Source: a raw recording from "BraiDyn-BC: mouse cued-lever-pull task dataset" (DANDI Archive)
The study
Water-restricted, head-fixed mice learned over 15 sessions to pull a lever with the right forelimb after a tone for water, while the dorsal cortex was imaged. The same mice were also imaged at rest and, under anaesthesia, during sensory stimulation. The collection relates cortex-wide activity to movement and learning.

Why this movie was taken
It is one of many recordings, an awake resting session after the day 15 task, with the mouse satiated. Female VG1-GC#73 (VGluT1-Cre::Ai162, 133 days) expresses GCaMP6s in excitatory neurons; the signal is population activity through intact skull, not single cells. No tones or rewards; the lever is free. Left panel: blue-excited fluorescence, fixed contrast. Right panel: blue minus violet dF/F (brighter = more active), against each pixel's 25th percentile in this clip, -3.7% to +33.2%; some blood-flow signal remains on vessels. Olfactory bulbs at top, visual cortex at bottom, left hemisphere left. Excerpt of 59.4 s, 199 frames, 0.3 s each (9 raw frames averaged, blurring faster events). Scale not recorded. Lever pulls: 7.1-7.6, 27.4, 38.4, 38.7-39.0, 44.3-44.5, 45.0, 50.7-51.0, 53.0, 58.9-59.4 s; licks 7.3-7.6 s. Load-sensor movement is highest at 38-40 s, also raised at 6-10, 44-46, 50-52 and 58-59.4 s.

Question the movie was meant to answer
How does activity across the dorsal cortex vary at rest, and does it relate to spontaneous movements?

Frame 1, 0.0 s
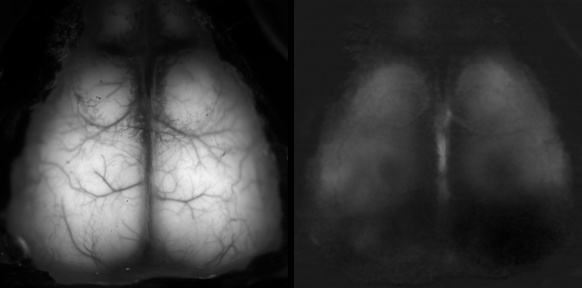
The dorsal cortex of an awake, satiated mouse is moderately active in its frontal and lateral parts, while visual cortex is subdued. Glutamatergic neurons here carry GCaMP6s, which brightens when spiking lets calcium in, so each patch sums many cell bodies, dendrites and axons, weighted toward the upper layers (in a model of a similar VGluT1 line, layer 2/3 gives the largest share, PMC7647397). GCaMP6s decays over hundreds of milliseconds or more, so the signal trails the spikes. The two hemispheres, joined through the corpus callosum, contain frontal motor areas behind the olfactory bulbs, somatosensory cortex in the middle and to the side, retrosplenial cortex along the posterior midline and visual cortex behind. In other mice, spontaneous movements and arousal recruit much of this sheet; the experiment asks whether that holds here without cues or rewards.

No pull or lick is logged now. Both frontal poles and lateral margins, probably motor and lateral somatosensory cortex, sit about 7-9% above their own low baseline, roughly symmetrically. Posterior cortex lies near baseline, and right visual cortex falls below it while the left does not, an asymmetry that could be neural or residual blood signal. The brightest strip follows the superior sagittal sinus between the hemispheres, so it most likely reflects incompletely corrected blood volume or flow rather than neuronal firing.

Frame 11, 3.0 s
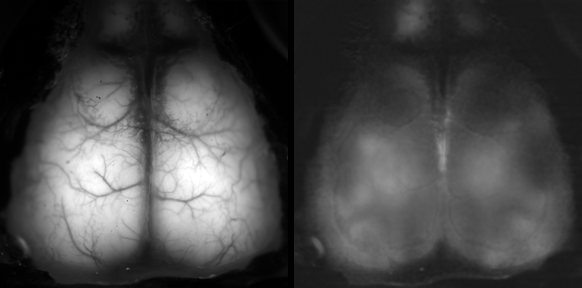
The cortex drops into a brief lull, then switches within about half a second to a widespread, bilateral active state. The frontal and lateral activity fades by 0.6-0.9 s, leaving a small patch in right posterolateral somatosensory cortex. Nearly all cortex lies below baseline at 1.2 s. Weak frontal and lateral activity returns at 1.8-2.1 s and a left somatosensory focus at 2.4 s. By 3.0 s both hemispheres light up, most strongly in medial somatosensory cortex, probably limb and trunk areas, and in visual cortex, while much of frontal cortex stays lower.

This near-mirror pattern suggests shared thalamic or arousal drive plus callosal coupling. No pull or lick is logged, but the load sensor averages 1.0 over 2-4 s against 0.2 before, so a small postural shift probably accompanies the burst. In other mice, startle or twitching briefly activates broad sensory regions (PMC10592480). Faint vessel outlines sharpen as the cortex brightens, as absorbing vessels over a brighter cortex would.

The left olfactory bulb stays active through the lull, then rises with the burst more than the right, possibly mitral and tufted cells responding to sniffing. The sinus stays bright even during the lull, supporting a vascular origin. The right visual dip lasts until about 1.5 s, so it could be reduced firing or slow blood signal.

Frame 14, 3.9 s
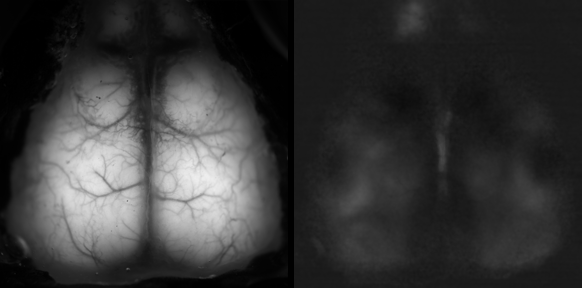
The widespread active state peaks near 3.3 s and collapses within about 0.6 s, so this was a brief burst of population activity rather than a lasting change of state. Activity does not fade evenly. At the peak it strengthens in visual cortex and in a strip just in front and to the side of it, probably posterior barrel or association cortex, while medial somatosensory cortex stays high at 13-15%. By 3.9 s medial somatosensory and visual cortex are only weakly active, the posterolateral strips remain the clearest cortical foci on both sides, and medial frontal cortex falls to or below its low baseline.

GCaMP6s clears slowly, so such a fast drop suggests that firing stopped abruptly and that part of the rise may not have been calcium. A spot outside the cortex brightens and fades with the adjacent posterior cortex, most simply because it reflects that cortex's fluorescence, so it is no independent sign of brain motion. The regional, bilateral pattern favours neural activity. The left olfactory bulb rises and falls with the burst about one frame later, possibly through sniffing that accompanies the small movement. No pull or lick is logged.

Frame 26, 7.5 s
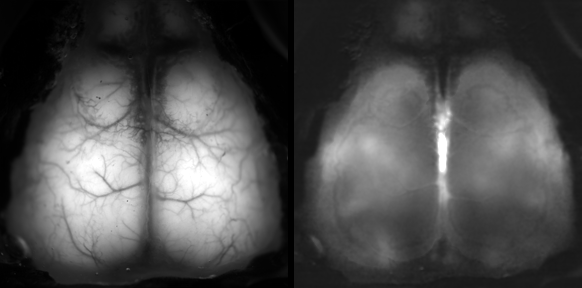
The resting cortex cycles through several short-lived patterns, then enters its strongest activation so far as the mouse pulls and licks. After near-silence at 4.5 s, a right frontal and a right lateral focus appear at 4.8 s, and visual and retrosplenial cortex become active on both sides by 5.1-5.4 s while medial somatosensory cortex falls below baseline, roughly the reverse of the earlier burst. That fades, and by 6.3 s most of the cortex is low.

From 6.6 s, before the pull logged at 7.1 s, frontal motor and lateral somatosensory cortex rise, about twice as strongly on the left by 6.9 s, the side that controls the right forelimb. This could include preparation, but load-sensor movement averages high over 6-8 s, so earlier body movement is not excluded. At 7.5 s nearly all dorsal cortex is active, with somatosensory cortex strongest, slightly more on the left, as expected for right-forelimb feedback. Raw fluorescence also rises there, supporting a real calcium increase. Licking and arousal probably broaden it.

The sinus flares abruptly at 7.2 s and signal appears outside the cortex, so blood signal or slight motion may inflate the apparent size, although the vessels shift very little sideways.

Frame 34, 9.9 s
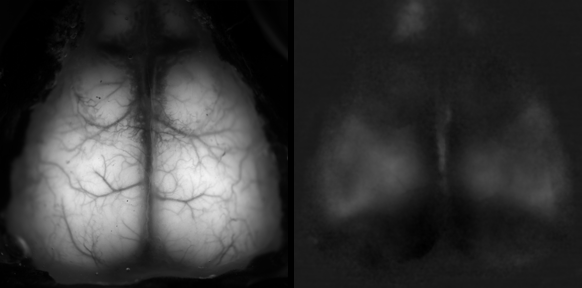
The movement-related activation shrinks from a cortex-wide response to a bilateral somatosensory one, then subsides to about a third by 9.9 s. At 7.8 s the left anterolateral somatosensory focus, probably including forelimb cortex, is still strong just after the right-forelimb pull. By 8.4 s frontal motor cortex is fading while the strongest activity lies in medial somatosensory cortex on both sides, probably hindlimb and trunk areas, where it holds near 25% on the left and about 20% on the right through 9.3 s. Load-sensor movement averages high over 8-10 s with no pull or lick logged, so postural or limb feedback could sustain it. Posterolateral strips persist around a less active lateral area, probably barrel cortex.

Between 9.3 and 9.9 s activity drops steeply, and medial visual and retrosplenial cortex fall below baseline, through reduced firing or residual delayed blood signal. Both olfactory bulbs rise with the somatosensory response, the left more, then fade with it, possibly with sniffing during movement. The sinus flare fell by more than half within 0.3 s and then lingered at a lower level, so a fast optical or motion part probably sat on a slower blood signal.

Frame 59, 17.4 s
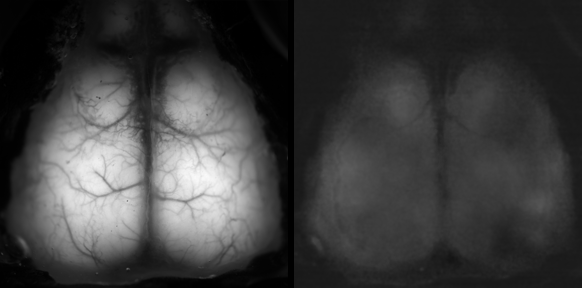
The resting cortex keeps moving through distinct patterns with no pull, lick or flagged movement, so large activity swings here do not require overt movement. Somatosensory activity gives way to frontal motor activity by 11.1 s, which extends through right somatosensory cortex to the right lateral margin by 11.7-12.0 s and into both hemispheres by 12.6 s while visual cortex stays low. At 12.9 s nearly the whole dorsal cortex is briefly active. By 13.8 s only the back remains: both visual cortices are strongly active, most at their lateral edges, and frontal cortex falls below baseline, deepest at 14.1 s. Anterolateral frontal strips then join weaker visual activity at 15.0 s, with somatosensory cortex between them low.

These shifts between front and back probably reflect changing cortical and thalamic network drive, though whisking, facial or eye movements could contribute. In other resting mice, frontal fluctuations also occur without detectable movement or sensory input (PMC10592480). At 16.2 s the cortex is nearly quiet, apart from faint retrosplenial strips and a right lateral patch. The low, diffuse rise at 17.4 s, with a left medial frontal focus, may be mild arousal.

The sinus turns dark from 13.8 s, fitting changing blood signal.

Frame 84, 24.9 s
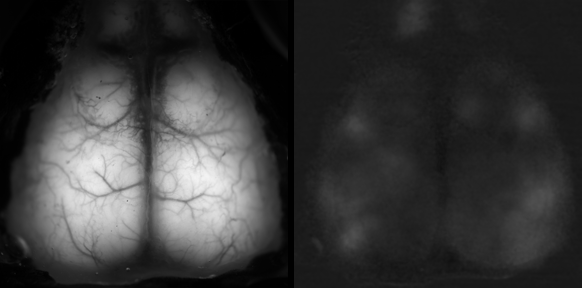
The resting cortex produces a strong posterior and somatosensory burst, then passes activity forward and dwindles into patchy patterns, again with no pull, lick or flagged movement. By 18.0 s medial somatosensory cortex (left 14%, right 10%), the posterolateral strips and both visual cortices (17-20%) are active together, much as at 3.3 s, while frontal cortex stays low; load-sensor movement averages only 0.3-0.5, so this pattern does not need strong body movement. By 18.6 s visual activity outlasts the rest. At 19.8 s it persists, stronger on the right, as small frontal foci appear and medial and posterolateral somatosensory cortex fall below baseline. Frontal motor activity then broadens, joined by right lateral somatosensory cortex at 21.9 s, as visual activity weakens. The order resembles 13.8-15.0 s and could reflect corticocortical or thalamic coupling, though two instances do not establish a preferred sequence and unrecorded whisking or eye movements could drive it.

At 22.5 s the cortex is nearly quiet, with a midline low. At 23.4-23.7 s left posterolateral cortex is suppressed while right visual cortex is weakly active, so hemispheric coupling is not rigid. Frontal cortex flashes on both sides at 24.0 s (9-12%). By 24.9 s paired anterolateral foci appear, probably in orofacial or forelimb somatosensory cortex, alongside posterolateral activity. The left olfactory bulb rises with the 18.0 s burst and again, more weakly, by 24.9 s.

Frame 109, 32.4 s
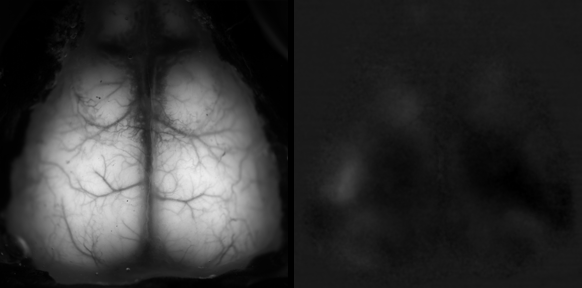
The cortex gives a clear, left-biased somatosensory response to a brief lever pull, falls into deep suppression, then recovers through frontal bursts without a logged action. At 26.1-26.4 s both frontal motor regions are active, with weaker retrosplenial activity, then fade. From 27.3 s, around the pull logged at 27.4 s, medial somatosensory cortex and the posterolateral strips rise and peak at 27.6-27.9 s, medial cortex at about 16% on the left against 11% on the right, with little frontal activity. The left bias fits right-forelimb feedback. This is nearly as strong in left medial somatosensory cortex as at 7.5 s but far more confined, so licking and stronger movement (load about 2 then, 0.7 now) probably drove the cortex-wide spread there. Frontal activity has also come and gone without pulls, so it need not be preparation.

By 28.8 s medial frontal and lateral posterior cortex fall well below baseline, probably through reduced firing plus delayed blood absorption. Paired anterolateral frontal strips flare at 29.1 s (9-13%) while right visual cortex stays suppressed, posterior cortex drops again at 30.3 s, and a broad bilateral rebound follows by 31.2 s. The sinus stands out at 28.8 s only because its surroundings have darkened. By 32.4 s a left lateral focus, probably barrel cortex, outlasts the rebound while right somatosensory cortex is suppressed, favouring local neural activity, perhaps from whisking.

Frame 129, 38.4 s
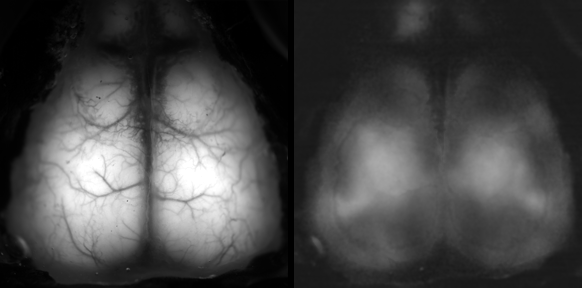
The cortex falls into near-global quiet, recovers through changing patterns, then enters a strong somatosensory activation as the mouse moves and pulls. By 33.3 s both hemispheres sit below baseline, more uniformly than at 28.8 s, and the left lateral focus is gone. Frontal and lateral cortex with retrosplenial strips light up at 33.9 s, with no visual activity before them, and broad activity at 34.5 s narrows by 34.8-35.1 s to medial somatosensory and posterolateral cortex, stronger on the left, with left but little right visual activity. Load-sensor movement averages 0.7 over 34-36 s, so a small movement may contribute. By 36.3 s this gives way to weak frontal and lateral activity, all without logged pulls.

Medial somatosensory cortex is weakly active again at 37.5 s, just before flagged movement, climbs to 10-12% at 38.1 s and about 20% by 38.4 s together with the posterolateral strips, while frontal and visual cortex rise less. The near-symmetry suggests limb and trunk feedback from whole-body movement more than right-forelimb control alone. Raw fluorescence brightens in the same areas, supporting real calcium entry. The left olfactory bulb rises with both somatosensory episodes, possibly as sniffing accompanies movement.

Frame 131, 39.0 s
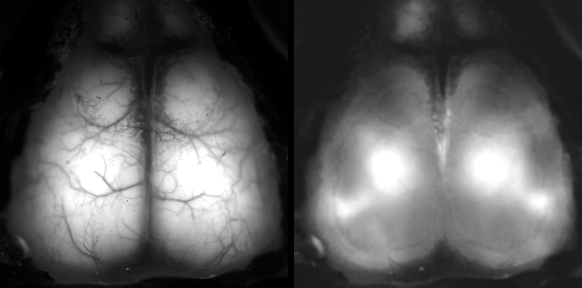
The somatosensory response keeps building through the second pull (38.7-39.0 s), while load-sensor movement is at its highest, and activity spreads across nearly the whole dorsal cortex. At 38.7 s medial somatosensory cortex is broadly active on both sides. By 39.0 s it peaks in a compact focus in each hemisphere, probably hindlimb and trunk cortex, at the top of the display range. The posterolateral strips strengthen with it, while the lateral area between, probably barrel cortex, and anterior frontal cortex rise less.

The foci are nearly symmetrical and slightly broader on the right, so right-forelimb feedback, which should favour the left, cannot explain them alone. Sustained postural or hindlimb effort probably drives continued spiking, and GCaMP6s sums it. In other mice, running strongly activates hindpaw cortex with little net anterior lateral frontal activation (PMC10592480), much like this pattern. The diffuse rise could reflect arousal.

The sinus flares at 38.7 s and eases while the foci still grow, so this artefact does not account for them.

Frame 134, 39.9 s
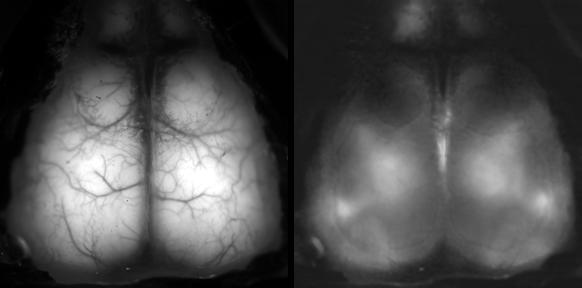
The somatosensory response holds near its peak for about 0.3 s after the pull ends, then declines quickly. Both medial somatosensory foci remain at the top of the display range at 39.3 s, the right already slightly smaller. They shrink by 39.6 s and are much weaker and more diffuse by 39.9 s. Raw fluorescence dims there too, supporting a real calcium decline. Firing probably fell sharply at about 39.3-39.6 s, leaving GCaMP6s to clear, perhaps because limb and trunk effort eased or the neurons adapted; the load sensor, averaged over 38-40 s, cannot show whether movement had already stopped.

The compact posterolateral foci fade less and now rival or exceed the medial ones, suggesting separate input, possibly whisker or association activity. Lateral frontal cortex returns towards its low baseline, so motor areas are not sustaining the response. The left olfactory bulb stays active until the foci decline.

The sinus flares again at 39.3 s without a matching cortical surge, again pointing to motion or blood signal.

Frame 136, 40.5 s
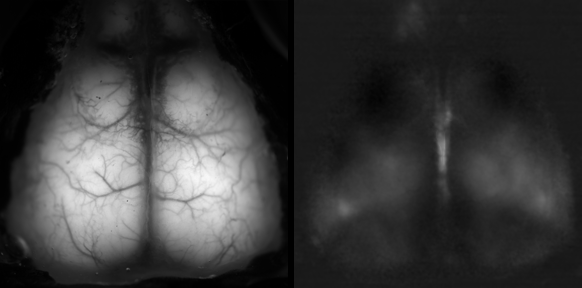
The movement-related response is now ending across the whole cortex around the close of the flagged movement period at about 40 s, and the lateral frontal areas drop below their own baseline. Medial somatosensory cortex dims steadily on both sides through 40.2 s, and by 40.5 s only a weak, diffuse band remains, slightly broader on the right. Raw fluorescence falls there too, as expected if firing has largely stopped and calcium is clearing. Visual and retrosplenial cortex return close to baseline.

The paired frontal dips, already clear at 40.2 s, probably combine reduced motor-area firing with delayed blood absorption after the strong activation. The posterolateral foci on both sides now exceed the medial ones, the left a compact point and the right a longer streak of similar strength, which supports partly separate input. The left olfactory bulb finally fades with the somatosensory response, perhaps as sniffing eases.

The sinus stays bright while cortex dims, which favours a slower blood component there.

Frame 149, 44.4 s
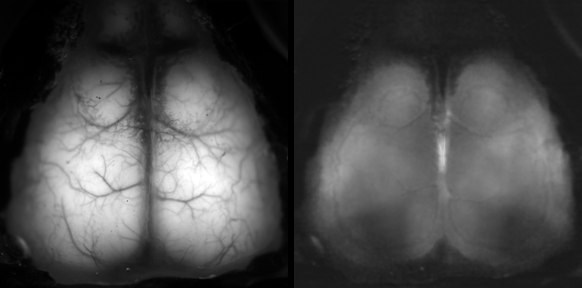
After a post-movement low, the cortex rebuilds activity from front to back for more than two seconds before the next pull, beginning before the flagged movement. By 41.1 s somatosensory activity has gone and both visual cortices fall well below baseline, through reduced firing or delayed blood absorption. Frontal motor regions recover by 41.7 s and reach 9-11% at 42.0 s while visual cortex is still low, so frontal activation here does not follow visual activity. Lateral somatosensory foci, probably barrel or orofacial cortex, join on both sides by 42.3-42.6 s with weaker medial patches, followed by retrosplenial and medial visual cortex at 43.2-43.8 s. Rising arousal, preparation or unrecorded whisking could drive this build-up; load-sensor movement averages only 0.2 over 42-44 s.

During the pull at 44.4 s nearly all dorsal cortex is active, but lateral somatosensory cortex leads and lateral visual cortex stays relatively low. The medial foci of 39.0 s do not return, so this movement probably engages different body parts. The left olfactory bulb dips below baseline from 42.0 to 43.2 s as cortex rises, so bulb and cortex can part company before movement.

The sinus holds steady until 43.5 s, then flares at 44.4 s, so blood signal or slight motion may inflate the final spread.

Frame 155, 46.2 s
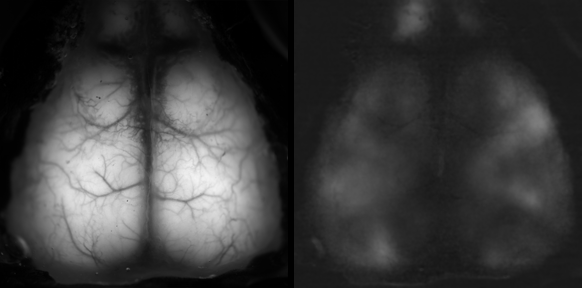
The broad activation around the pulls resolves into a bilateral somatosensory pattern, then collapses around the end of the flagged movement period at 46 s. Through the pull at 45.0 s, activity concentrates in anterolateral somatosensory cortex, probably forelimb or orofacial, and extends medially without the compact foci of 39.0 s. The right side is strongest (about 22% against 15% on the left), so right-forelimb feedback alone is a poor explanation; left-limb or facial movement may contribute. By 45.6 s active bands surround a quieter lateral area on each side, probably barrel cortex.

A left visual focus emerges by 45.3 s without an equally strong right partner and persists, suggesting local visual or association input. Between 45.6 and 46.2 s frontal and medial somatosensory activity falls steeply, leaving right anterolateral and posterolateral patches and the left visual focus. The left olfactory bulb rises from 44.7 s and fades later than the cortex, possibly with sniffing.

The sinus flare fades by 45.6 s, before the main somatosensory decline, so that artefact cannot explain these regional patterns.

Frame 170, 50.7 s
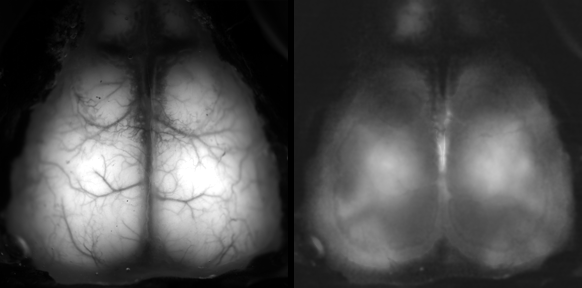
The cortex passes from post-movement suppression through visual and then weak frontal activity, then returns to the strong medial somatosensory state as the mouse moves and pulls. By 46.8-47.1 s frontal and lateral areas lie well below baseline, probably through reduced firing plus delayed blood absorption. Visual cortex and paired retrosplenial strips recover by 47.7 s. At 48.0 s left visual cortex is strongly active (11%) while the right fades to near baseline, and the left stays active for about two seconds, so the two sides uncouple here. Frontal motor regions rise weakly at 48.6 s, slightly more on the right. Visual-then-frontal order has appeared before, but frontal activity at 33.9 and 41.7 s had no visual lead, so a fixed network order is doubtful.

After near-quiet at 49.2 s, right medial somatosensory cortex activates at 49.8 s, just before flagged movement, perhaps from a small postural adjustment. By 50.7 s, at pull onset, both medial areas are strongly active, with lateral frontal cortex much lower. This resembles 38.4 s more than 44.4 s, favouring limb and trunk feedback. Raw fluorescence brightens there, supporting calcium entry, but the sinus flare means that blood signal or slight motion may inflate the wider rise.

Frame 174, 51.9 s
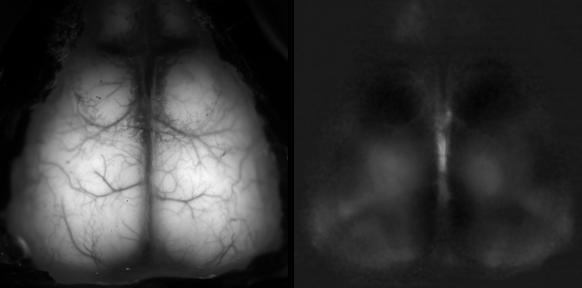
The movement-related somatosensory response peaks at the end of the pull (51.0 s) and collapses within about a second. At the peak, medial somatosensory cortex is most intense in a compact left focus, while the right response is broader and reaches anterolaterally; posterolateral strips rise on both sides. The left peak fits right-limb feedback, but the broad right response again points to wider postural effort. The right anterolateral part fades first, by 51.3 s, probably as a brief limb or facial input ends. Load-sensor movement is averaged over 50-52 s, so it cannot show whether movement ended before the activity.

By 51.9 s only weak medial foci and strips remain, and raw fluorescence has dimmed, as expected when firing drops and calcium clears. Frontal motor and retrosplenial areas fall below baseline, repeating the frontal suppression after earlier movements, through reduced firing, delayed blood absorption or both. The left olfactory bulb fades alongside cortex, perhaps as sniffing eases. The sinus remains bright, which favours a slower blood signal there.

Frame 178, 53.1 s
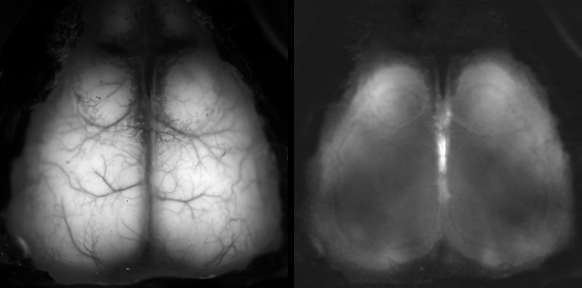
The cortex swings from deep frontal suppression into a motor-dominated activation around the pull logged at 53.0 s, without the medial somatosensory surge seen at 50.7 s. At 52.2 s frontal and lateral areas fall further below baseline as the last medial foci fade. Frontal cortex returns to just above baseline by 52.5 s and is weakly active by 52.8 s, together with visual and posterolateral cortex, while lateral somatosensory cortex stays low. This recovery precedes the logged pull and could include preparation, but similar frontal rises have occurred without pulls.

By 53.1 s frontal motor regions and the anterolateral margins lead at about 20%, with the left anterolateral frontal area brightest, as expected for right-forelimb control. Medial somatosensory cortex stays comparatively low. Load-sensor movement is only slightly raised (0.6 over 52-54 s), yet the pull at 27.4 s, with similar movement (0.7), recruited medial somatosensory rather than frontal cortex. The amount of movement therefore cannot explain the difference; posture or the way the lever was moved may. The sinus flare means that blood signal or slight motion may inflate the diffuse rise. The olfactory bulbs do not join it.

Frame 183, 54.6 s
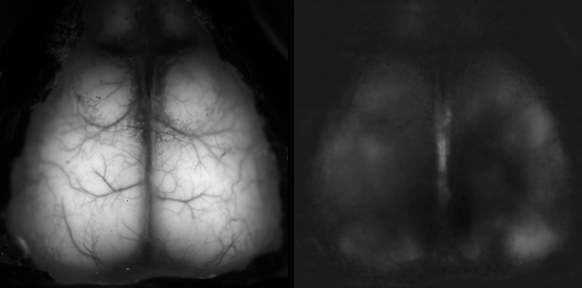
Activity passes from frontal motor cortex into lateral motor and somatosensory cortex just after the pull, then collapses within about 0.6 s. Frontal activity holds to 53.7 s while the anterolateral margins strengthen on both sides, and medial frontal cortex fades by 54.0 s. A left somatosensory focus, probably forelimb cortex, builds and spreads towards the midline, reaching about 16% medially at 53.7 s against 10% on the right. This left bias and its lag behind frontal activity fit right-forelimb feedback, while the strong right anterolateral margin suggests orofacial or left-limb involvement. The compact medial foci stay absent. Load-sensor movement rises only to its session average (1.0 over 54-56 s), so some body movement follows this pull, though much less than at 38-40 or 50-52 s.

The sinus flare peaks at 53.7 s, but the regional pattern persists at 54.0 s, so that artefact cannot explain it. By 54.6 s right medial cortex is low, through reduced firing or delayed blood absorption, while a right lateral visual focus brightens with only a weak left partner, suggesting local visual or association input. The left olfactory bulb rises modestly at 53.7-54.3 s and then fades.

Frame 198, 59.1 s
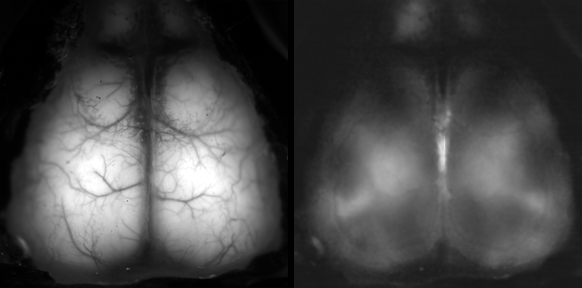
The cortex falls into post-pull suppression, passes through an unusually one-sided visual activation, then re-enters the medial somatosensory state as the mouse moves and pulls. By 55.2 s frontal and lateral cortex lie well below baseline while visual cortex, especially the right, stays active, so suppression is regional; reduced firing and delayed blood absorption could both contribute. Right visual cortex reaches 11% at 55.5 s. Weak activity returns by 57.0 s in medial frontal, left lateral and both visual areas.

At 57.6 s right visual cortex brightens to about 22% with only 3% on the left, without logged action or a sinus flare. This favours local neural activity, perhaps from left-field visual input or internal drive.

Medial somatosensory cortex begins rising weakly on both sides by 58.2 s, as the flagged movement period starts but before the 58.9 s pull, while frontal cortex is low. By 59.1 s it is strong with the posterolateral strips, and raw fluorescence brightens there. Its early start ties the pattern to the accompanying body movement more than to the pull alone, although the sinus flare means that blood signal or slight motion may inflate the wider rise. The left olfactory bulb rises too.

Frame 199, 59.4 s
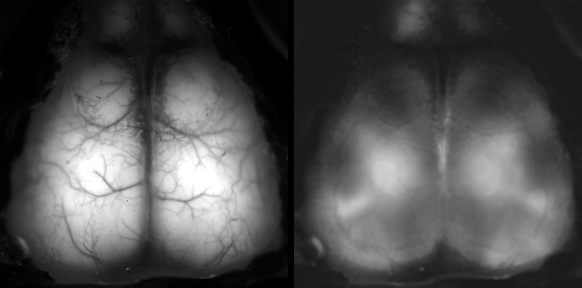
The medial somatosensory response is still building on both sides as the pull and flagged movement continue, so the excerpt ends before its decline. The left focus is the brighter and more compact (25% against 22%), while the right response reaches anterolaterally, much as at 51.0 s. The left bias fits right-limb feedback, but the strong right partner again points to trunk and limb effort on both sides. Continued spiking, summed by slow GCaMP6s, probably drives the growth.

The posterolateral strips strengthen in step, and visual cortex rises by as much as medial somatosensory cortex in this step, though it remains lower overall, with a right-sided patch near its rear edge. Lateral frontal cortex stays at 2-3%, so this state is not a uniform arousal-driven rise. The left olfactory bulb strengthens with the somatosensory response.

The sinus dims while the foci grow, so its artefact does not account for them. Across this excerpt, large activity swings also occur without logged actions, while this somatosensory pattern is strongest during flagged movement.

